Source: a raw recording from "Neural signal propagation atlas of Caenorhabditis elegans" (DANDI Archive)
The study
The authors activate single head neurons of C. elegans one at a time with light while imaging calcium across the head, to measure how activity passes between neurons and compare this with the anatomical wiring.

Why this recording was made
It is one of many, collected to sample many neuron pairs; this excerpt was not chosen for what it shows. Worm 6 is a young adult, strain AML462 (wild-type background), immobilized but awake; pharyngeal pumping can be visible in these recordings. Neurons express nuclear GCaMP6s (brighter = more calcium) and the light-activated actuator GUR-3/PRDX-2. Left: fluorescence; small spots are neuronal nuclei, much larger blobs probably not neurons. Right: dF/F against the first 7 s, orange up, blue down, saturating at ±62%, each frame averaged with the one before. A ring marks the laser's aim from 3 s before each two-photon pulse, red during it: RIML at 7.5-8.0 s, an unidentified neuron at 38.3-38.8 s. Clip 0-59.01 s, 2 volumes/s; scale not recorded. Frames are maximum projections of about 25 planes, so depth is lost. No motion or bleaching correction: movement gives paired orange and blue edges, and a flash only during a pulse can be laser artefact.

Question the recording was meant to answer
Does calcium change in the targeted neuron or in other neurons around each pulse, and if so where, when and in which direction?

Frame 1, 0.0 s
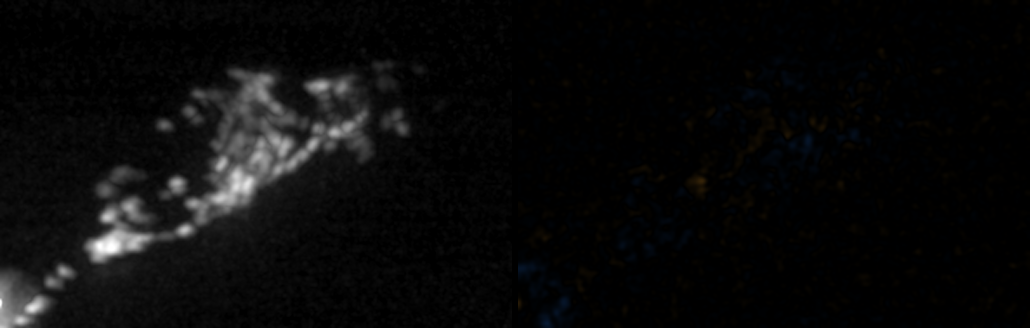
The worm's head nervous system is at rest in the sense that no neuron has yet been stimulated, although an awake animal's neurons are spontaneously active. The dense nuclei are probably the head ganglia around the nerve ring, where sensory neurons, interneurons and motor neurons exchange signals through chemical synapses, gap junctions and diffusing peptides. The chain of nuclei running away from them probably leads along the ventral side toward the retrovesicular ganglion and nerve cord, which would put the nose at the opposite end. The large blob beyond the chain is probably not neuronal.

Calcium enters when a neuron depolarizes, and nuclear GCaMP6s reports it with some delay. Light acting on GUR-3/PRDX-2 should depolarize the target. The first target, RIML, is an interneuron/motor neuron that releases tyramine and, from other work, is tied to the backward-movement circuit with AVA and AVE. The test is whether its activation spreads to partners or suppresses them.

Most nuclei now sit near their 7-s mean. One relatively isolated nucleus behind the dense group is slightly above it, and the blob region and nearby cord are slightly below. These could be small spontaneous fluctuations or slight movement; static brightness alone does not rank neurons by activity, because expression also varies.

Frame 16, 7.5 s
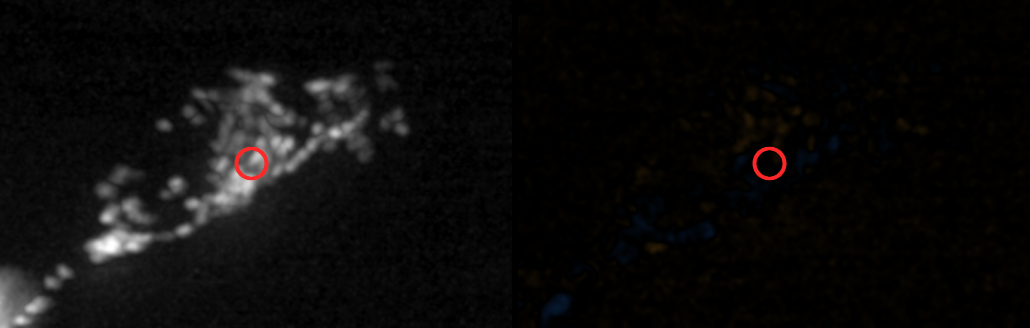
The head neurons stay near baseline through the seven seconds before stimulation, and RIML shows no calcium rise as its pulse begins. Nuclei drift slightly above or below their own mean without a sustained or spreading change; that mean comes from this same period, so small deviations are expected. The isolated nucleus behind the dense group, slightly high at first, falls slightly below its mean by 2.5 s, favouring a brief fluctuation or slight movement over a lasting active state.

RIML's silence does not yet mean the stimulation failed. GUR-3/PRDX-2 must first depolarize the cell, probably through slower signalling than a directly light-gated channel, and calcium must then reach the nucleus and bind GCaMP6s. Averaging with the preceding, unstimulated volume further dilutes any early rise. The faint increase in nuclei beside RIML and decrease along the ventral chain are no larger than earlier flicker, and the faint increase extends into cell-free background, so neither can be called signal propagation.

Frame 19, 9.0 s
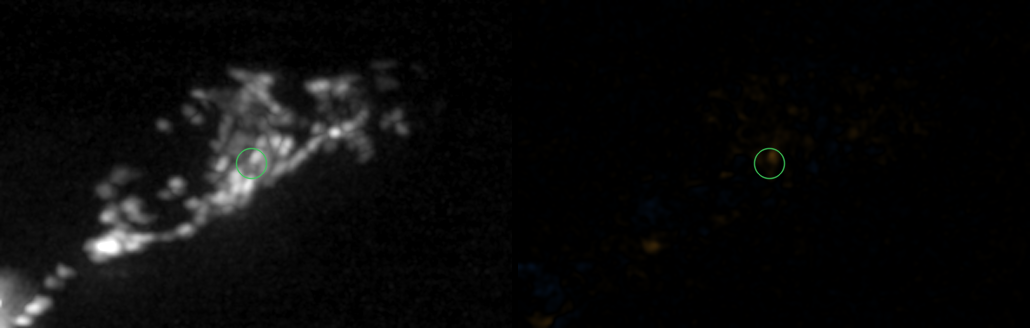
Calcium begins to rise at the edge of RIML's aim, but a lasting rise in RIML itself is not yet secure. In the 8.0 s volume the nucleus at the aim's centre, probably RIML, brightens by about 40%, then falls back to within about 8% of baseline by 8.5 s. Stray laser light lifts the cell-free background in that same volume, and calcium cleared within half a second would be unusually quick for GCaMP6s, so most of this flash is probably artefact. A nucleus on the dorsal-anterior side of the aim behaves differently: it stays about 20-30% up at 8.5 and 9.0 s, after the light has gone. That is plausibly calcium, either in an overlapping neighbour reached by the light or coupled to RIML, or in RIML itself if the aim is slightly off; lost depth leaves this open.

No clear spread to more distant partners is visible yet. A nucleus in the bright posterior ventral cluster, probably the retrovesicular ganglion, also rises at 8.5-9.0 s, but it was already faintly raised at 7.5 s, so spontaneous activity or slight movement explains it as well as signalling from RIML. The decreases along the ventral chain deepen at 8.0 s and then mostly fade, which does not support sustained inhibition.

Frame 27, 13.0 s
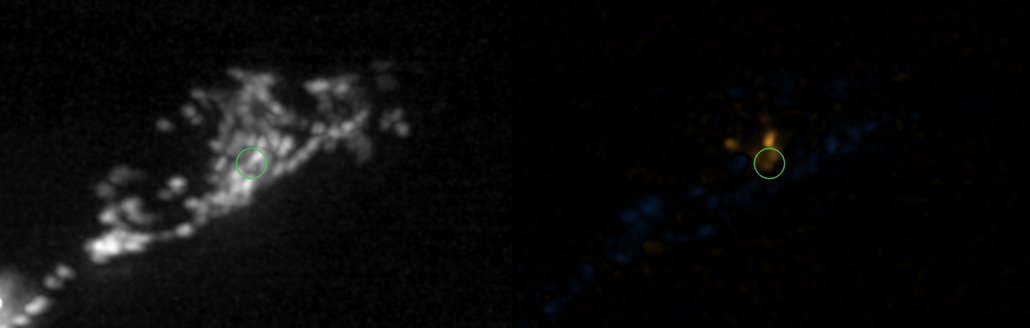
RIML now starts a calcium rise that lasts, but several neighbours rise before it. A small nucleus dorsal and posterior to RIML switches on at 9.5 s and holds about 60% above baseline from 11 to 13 s. The nucleus immediately dorsal to RIML climbs from about 9.5-10.5 s to nearly double its baseline by 13.0 s, exceeding the target, so RIML's blurred light cannot account for it. The dorsal-anterior nucleus stays 25-40% up. The nucleus at the aim's centre remains within about 10% of baseline until 10.5 s and reaches about 35% by 13.0 s; a lasting rise this long after the light cannot be laser artefact.

The staggered rises fit depolarization passing through synapses or gap junctions; RIM forms gap junctions with AIB, AVA and AVE (PMC8570696), but none of these is identified here. The order does not prove the route, because slow GUR-3/PRDX-2 signalling in RIML could already be working before its own nuclear calcium shows, and direct stimulation of the close neighbours or spontaneous activity remains possible.

The nucleus just posterior to RIML is about 15% low. Its decline is gradual and may have begun before the pulse, so inhibition is only one possibility. The broader ventral decrease at 13.0 s could equally be movement, and the retrovesicular nucleus keeps flickering.

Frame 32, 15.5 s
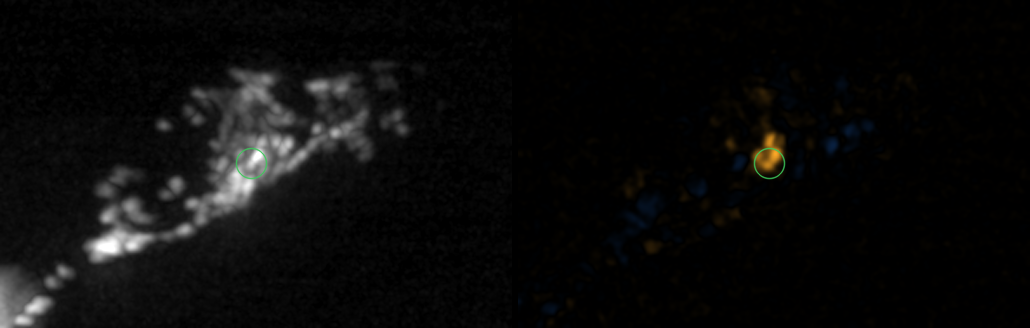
RIML's calcium keeps climbing long after the pulse ended. The rise at the target strengthens most clearly from 14.0 to 15.5 s, until it rivals the dorsal neighbour, which stays high, and the target is visibly brighter in the fluorescence itself. Such slow growth suggests prolonged depolarization, probably from lingering GUR-3/PRDX-2 signalling or mutual excitation between coupled cells, with nuclear GCaMP6s smoothing the time course. The active patch has several peaks, the strongest at RIML's dorsal-anterior edge by 15.5 s, so an overlapping neuron may contribute.

The small dorsal-posterior nucleus instead weakens, so its response, if evoked, is more transient. Farther dorsally, a faint, diffuse increase lingers from about 14.0 s, too weak to call recruitment.

The nucleus just posterior to RIML stays low, and another farther back is low from 14.0 s; both may be inhibited or drifting spontaneously. The broader ventral decrease partly recovers, which argues against bleaching as its main cause and favours movement or fluctuating activity.

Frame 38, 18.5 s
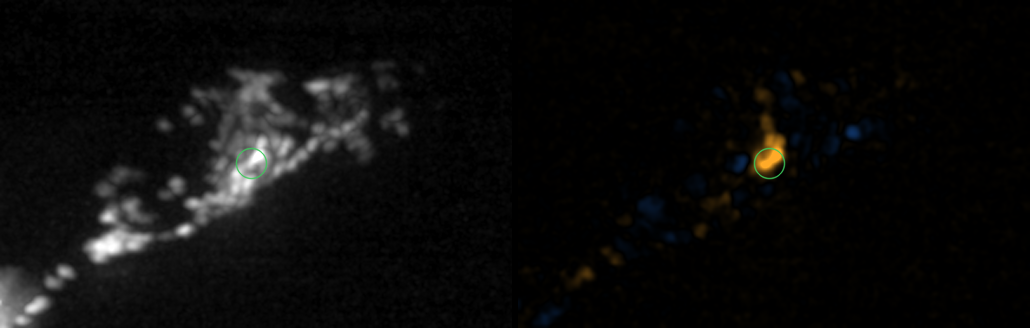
RIML becomes the most strongly active cell in its cluster, and its calcium peaks. The nucleus at the aim's centre more than doubles in brightness, from about 60% above baseline at 15.0 s to about 120% at 17.0-17.5 s, then stops climbing and stays near 100-115% to 18.5 s. A peak inside the target supports RIML itself responding, rather than only an overlapping neighbour. A climb lasting about 9 s after the light suggests prolonged depolarization, through lingering GUR-3/PRDX-2 signalling or recurrent excitation, smoothed by nuclear GCaMP6s.

The dorsal neighbour stays high, and a separate nucleus dorsal-anterior to it climbs from about 40% to 65%, which broadens the active patch at 18.0-18.5 s. Its slow, compact rise favours later recruitment over movement. A weak spot farther dorsally also strengthens at 18 s, but it fluctuates, and small increases and decreases appear along the ventral chain at 18.5 s, so movement could contribute there.

The small dorsal-posterior nucleus falls to about 20-25% above baseline. The nucleus just posterior to RIML stays low and deepens at 18.5 s, which keeps inhibition possible; the one farther back is recovering.

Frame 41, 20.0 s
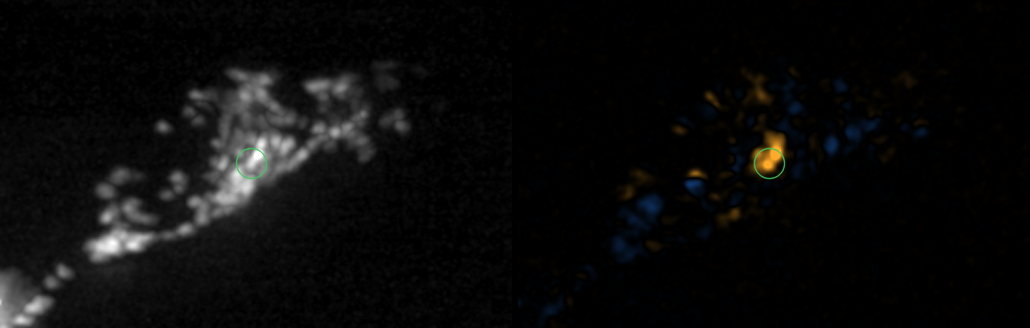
RIML stays strongly active about 12 s after its pulse, and its calcium has reached a plateau at roughly double its baseline. The rise resolves by 19.5-20.0 s into one peak inside the target and others on its dorsal-anterior side, which supports several overlapping active cells. The dorsal neighbour remains raised but eases slightly, consistent with slow calcium clearance beginning there, while the newer dorsal-anterior nucleus is still gaining.

Part of the head moves abruptly in the single volume at 20.0 s. The isolated nucleus behind the dense group jumps dorsally and several dorsal nuclei show paired gains and losses, while most of the head holds its position; a local muscle twitch or pharyngeal pumping could do this. In that same volume the decrease just posterior to RIML shrinks to a thin edge and the faint dorsal extension changes shape, so neither can be taken as a real recovery or fading.

Small decreases persist farther posterior and anterior from 18.5 s; spontaneous activity, drift or weak inhibition could explain them.

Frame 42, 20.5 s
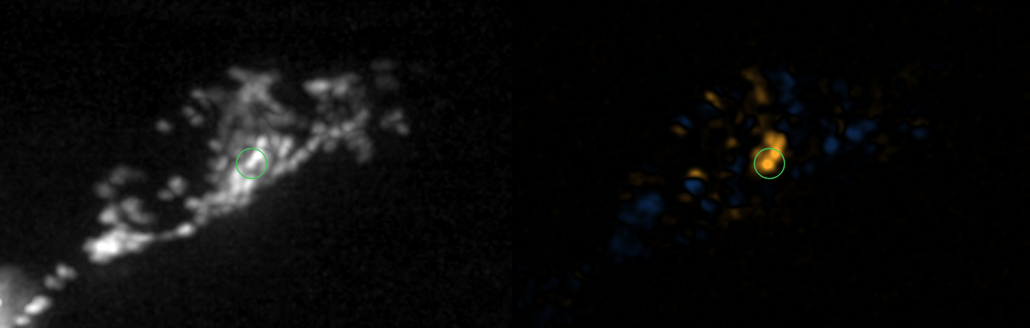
RIML stays strongly active about 12.5 s after its pulse ended, with no measurable change over this half second. The target, its dorsal-anterior neighbours and the dorsal neighbour all hold their raised calcium, which fits a shared plateau.

The small nucleus dorsal and posterior to RIML begins a second rise, brightening to about 70% above baseline after having almost faded. Its spot is compact and unpaired, so calcium entry is likelier than displacement, although it starts right after the twitch. A neuron that rises again without a new pulse may be spontaneously active, or driven by whatever drove the movement, which weakens the case that its first rise was passed on from RIML.

The twitch itself is already over. The isolated nucleus is back in place in this volume, and the paired edges still shown around it and the dorsal nuclei carry over from averaging with the previous volume. Mixed changes in the posterior ventral cluster are within its usual flicker, so they need not be calcium. Small anterior decreases persist near their earlier positions, so weak inhibition or drift remains possible there.

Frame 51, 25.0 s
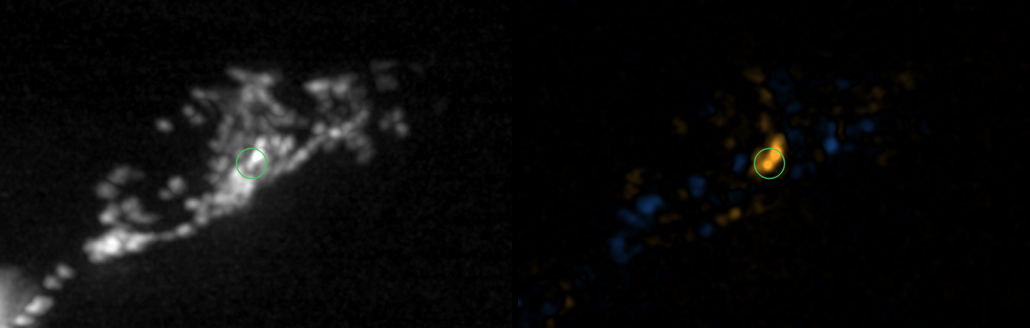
RIML stays strongly active about 17 s after its pulse, at roughly 90% above baseline, while the active patch contracts because one neighbour is clearing. The dorsal neighbour falls from about 75% above baseline at 22 s to about 40% by 25 s, whereas the target, the nucleus at its dorsal-anterior edge and the more dorsal-anterior nucleus beyond it hold their calcium. The cluster therefore contains cells with separate time courses, not one blurred response.

The paired edges around the isolated posterior nucleus vanish at 21.0 s, so the twitch was brief. The nucleus just posterior to RIML is about 25% low; its gradual fall leaves inhibition, spontaneous decline and small displacement all possible. The small dorsal-posterior nucleus stays about 60% up until 23.0 s, then fades to about 30%, suggesting fluctuating rather than sustained drive.

Nuclei anterior to RIML along the ventral chain also become lower, one of them only after about 18-20 s. The dorsal band outlasts the twitch, which keeps weak recruitment possible. Farther back, the nucleus above the posterior ventral cluster stays low, and the isolated nucleus falls from 24.0 s, without clear timing to RIML.

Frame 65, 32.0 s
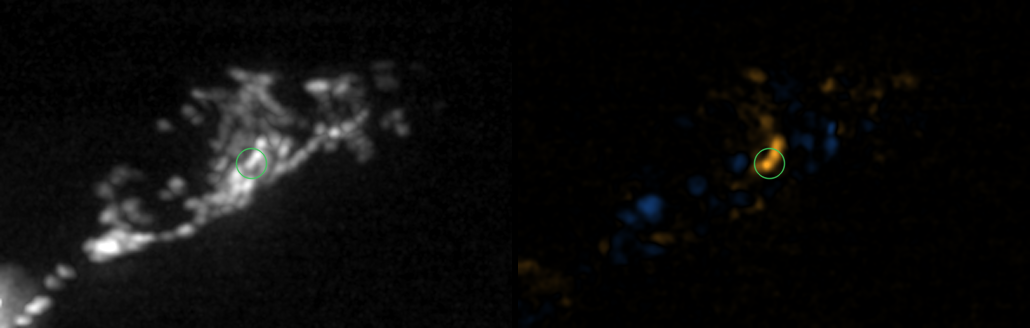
RIML remains active about 24 s after its pulse, still at about 80-100% above baseline with little decline. From 25.0 to 32.0 s the peaks in the target and at its dorsal-anterior edge persist, the second easing a little. Slow GCaMP6s unbinding alone, a matter of seconds in other work, is unlikely to hold the signal this long. RIML's cytoplasm probably still receives calcium, through prolonged GUR-3/PRDX-2 signalling or recurrent drive from coupled cells. The first explanation needs no network: in another recording of this dataset the target URXL also stayed raised about 20 s after one pulse. The more dorsal-anterior nucleus holds near 75%, but the original dorsal neighbour stays at only about half its peak.

The nucleus just posterior to RIML, one above the posterior ventral cluster, the isolated nucleus and nuclei anterior to RIML are all lower, by about 20-40%. Their round, unpaired decreases favour lower calcium or slow drift over a twitch. Tyramine from RIML could inhibit some of them, but they decline gradually, without a step at the pulse, so spontaneous change fits as well.

The weak dorsal band and spots along the ventral chain still fluctuate, giving no clear evidence of new recruitment.

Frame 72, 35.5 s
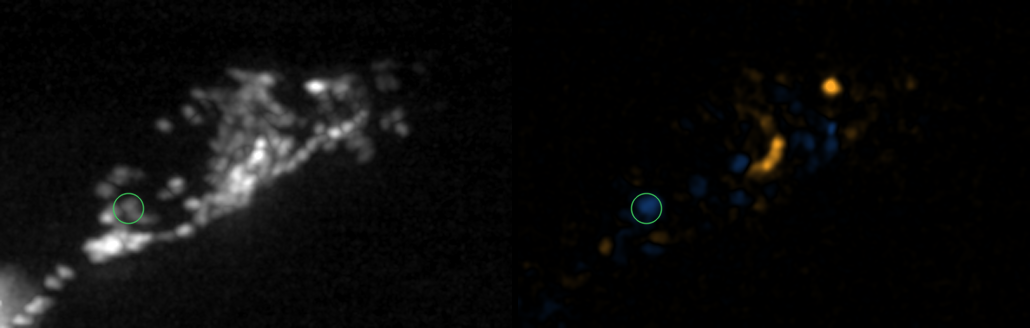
An anterior dorsal neuron, well separated from RIML, switches on without any new stimulus. It is faintly raised at 32.0-32.5 s, clear at 33.0 s, and about doubled by 34.0-35.5 s. Its nucleus also brightens in the fluorescence, and the rise is round with no paired decrease, so calcium entry explains it better than movement. It begins about 25 s after RIML's pulse, so spontaneous or sensory-driven depolarization is more likely than direct propagation, although a slow peptide effect cannot be excluded.

RIML remains active, but the target's sharp peak softens from about 34 s, and the raised calcium forms a more even arc with its dorsal-anterior neighbours, which hold steadier. Clearance now slightly exceeds influx in RIML.

The next target is the low nucleus above the posterior ventral cluster, not yet stimulated. Its calcium lies about 35-40% below its opening level after a long decline that has levelled off, so a response to the coming pulse should be judged against this low level rather than against the start of the clip.

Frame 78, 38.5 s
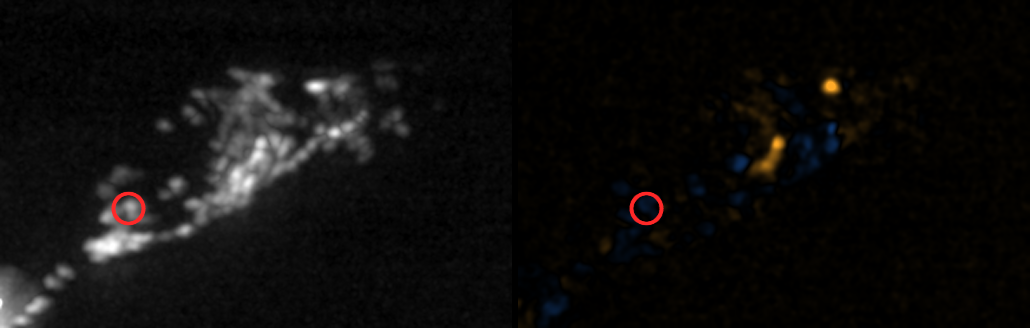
The second target brightens sharply during its pulse. Its calcium is low and flat through 38.0 s; in the 38.5 s volume the nucleus jumps to about 75% above that pre-pulse level, which brings it only to about its opening brightness. Stray laser light lifts the cell-free background in the same volume, and targets in other recordings of this dataset flash in the same way, so artefact is a large part of the jump and could hide any early calcium entry through GUR-3/PRDX-2. Only persistence after the pulse would separate them. No neighbour rises with it, so spread is not yet shown.

RIML's calcium is declining 30 s after its pulse, to about 65% above baseline, while the more dorsal-anterior nucleus stays at about 75%, so clearance exceeds influx in RIML but not in every cell of the cluster. A nucleus just ventral to RIML has begun to brighten since about 36 s, before this pulse, so the pulse cannot have caused it.

The anterior dorsal neuron stays at about twice its baseline, so its activation is sustained. Nuclei anterior to RIML continue a decline that began well before this pulse.

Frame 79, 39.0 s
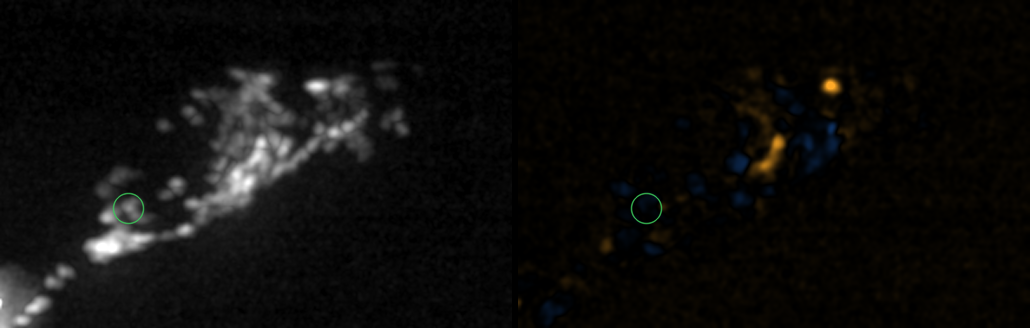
The second target dims again just after its flash, but not all the way. At 39.0 s the nucleus is still about 30% above its pre-pulse level, though below its opening brightness. This volume also catches the end of the pulse, because the cell-free background is still lifted, so it cannot yet separate calcium from stray laser light. A slow GUR-3/PRDX-2 response could be starting, as RIML's rise took seconds to build; a lingering artefact or a spontaneous upturn fits equally well.

No neuron near the target switches on. The decrease in the posterior ventral cluster breaks up, while scattered dips anterior to RIML and dorsally deepen slightly. These changes are within earlier flicker, so they do not show inhibition by the target. RIML's arc narrows a little, consistent with continuing clearance, and the anterior dorsal neuron stays strongly active.

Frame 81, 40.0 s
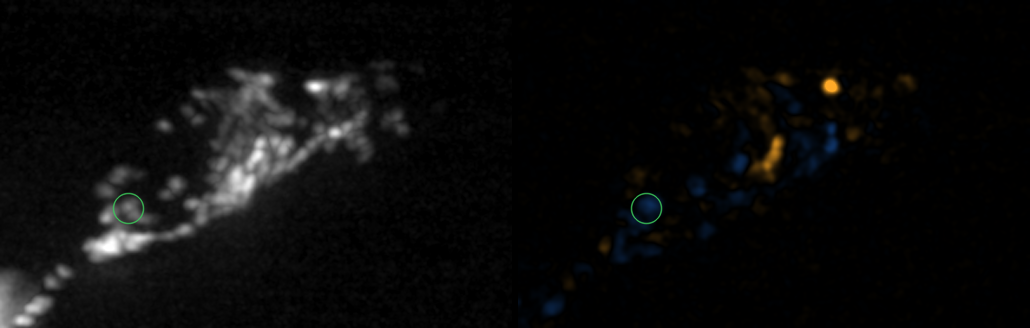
The second target loses most of its flash once the light is gone, but keeps a small excess. It is about 20% above its pre-pulse level at 39.5 s and about 15% at 40.0 s, when the background has returned to normal, against volume-to-volume scatter of about 5%. Most of the flash was therefore laser light. The remainder could be a weak calcium rise through GUR-3/PRDX-2, or the start of a spontaneous recovery. The nucleus is still clearly dimmer than at the start of the clip, because it had declined for half a minute before the pulse.

No neighbour shows convincing recruitment. By 40.0 s nuclei dorsal to the target are faintly raised while the posterior ventral cluster dips, a mixed pattern that slight movement or flicker could explain.

RIML's cluster stays active and the anterior dorsal neuron stays at about twice its baseline. The decrease just posterior to RIML eases slightly, and the anterior dips become patchier, so neither suggests new inhibition from this pulse.

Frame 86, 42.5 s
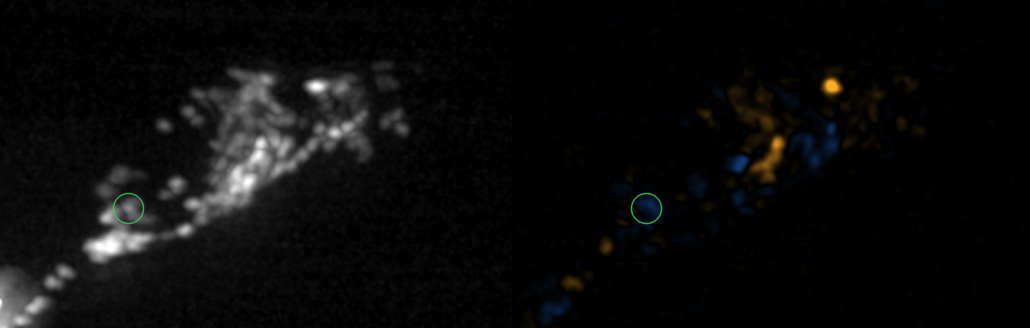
The second target shows at most a weak response about 4 s after its pulse. It dips to within about 10% of its pre-pulse level at 41.0-41.5 s, then stands about 20-30% above it at 42.0-42.5 s, while remaining below its opening brightness. This small, unsteady excess is much less than RIML's rise. GUR-3/PRDX-2 expression, aim or channel activation may limit it here, or the cell may simply be recovering on its own from a long decline.

With so uncertain a response in the target, changes elsewhere cannot confidently be called propagation. Tissue dorsal to RIML rises faintly from 41.0 s and most at 42.5 s. Its gradual start allows weak shared activity, but at 42.5 s the neighbouring decrease posterior to RIML sharpens and the ventral cord shows mixed gains and losses, so slight movement probably contributes.

RIML itself keeps clearing calcium, to about 50% above baseline, while the dorsal-anterior nuclei stay higher and the nucleus just ventral to it continues to brighten. The anterior dorsal neuron also stays strongly active.

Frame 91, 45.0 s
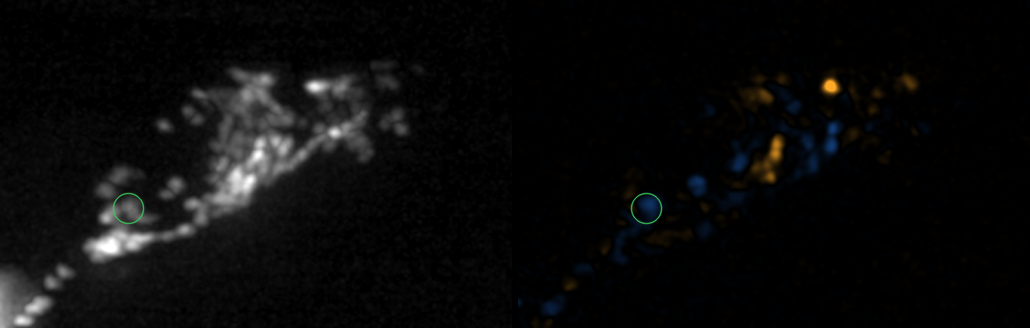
The second target's small excess shrinks by 45.0 s, about 6 s after its pulse. From 40 to 44.5 s it averages about 15-20% above its pre-pulse level, the largest step-up among more than 60 nuclei measured, before slipping back to about 10%. A weak evoked response is therefore possible, but a cell that was already drifting could recover this much unaided.

The isolated nucleus, between this target and the dense head ganglia, becomes a compact, round decrease by 45.0 s with no matching gain beside it. Lower calcium is plausible, but the cell has been low since long before this pulse, so spontaneous decline is likelier than evoked inhibition.

RIML keeps losing calcium: the nucleus at its aim is now only about 45% above baseline and no longer the strongest peak. The remaining signal lies in the two dorsal-anterior nuclei and in the nucleus just ventral to RIML, which is still gaining, so activity in the cluster has shifted between cells. The diffuse rise dorsal to RIML fades from 43.5 s and shrinks to a small dorsal patch. Mixed gains and losses along the ventral side suggest slight movement. The anterior dorsal neuron remains strongly active.

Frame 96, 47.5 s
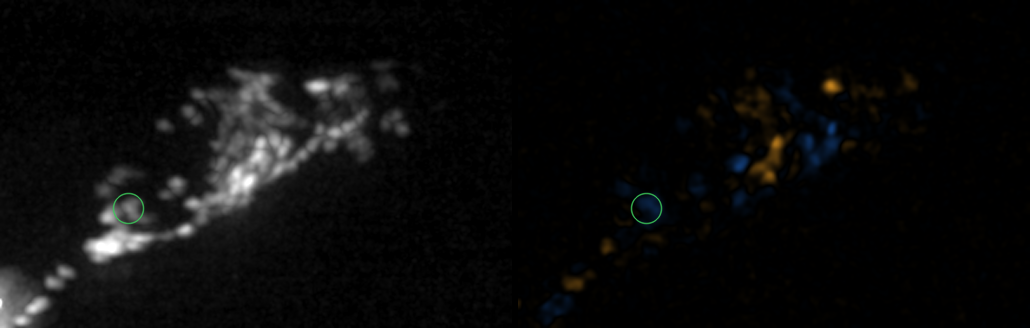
The anterior dorsal neuron begins to switch off. Its calcium, about twice baseline for over 10 s, falls from about 45.5 s to roughly 65% above baseline by 47.5 s. The gradual, unpaired decline suggests that influx has stopped or weakened while pumps clear calcium, with GCaMP6s unbinding smoothing the fall. It had switched on before the second pulse and outlasted it by several seconds, so this looks like the end of a spontaneous or sensory-driven active state rather than inhibition by that target.

The second target stays low through 46.5 s, close to its pre-pulse level, then rises again to about 25% above it by 47.5 s. The isolated nucleus between it and the head ganglia recovers at the same time, so a shared slow fluctuation or slight displacement is as likely as a late evoked response.

RIML continues to clear, and the nucleus at its aim is down to about 25-30% above baseline. The cluster's signal now lies mainly in its dorsal-anterior neighbours and in the brightening nucleus just ventral to it. The nucleus just posterior to RIML dips again, and mixed changes along the ventral cord at 47.5 s suggest that slight movement adds to the changes here.

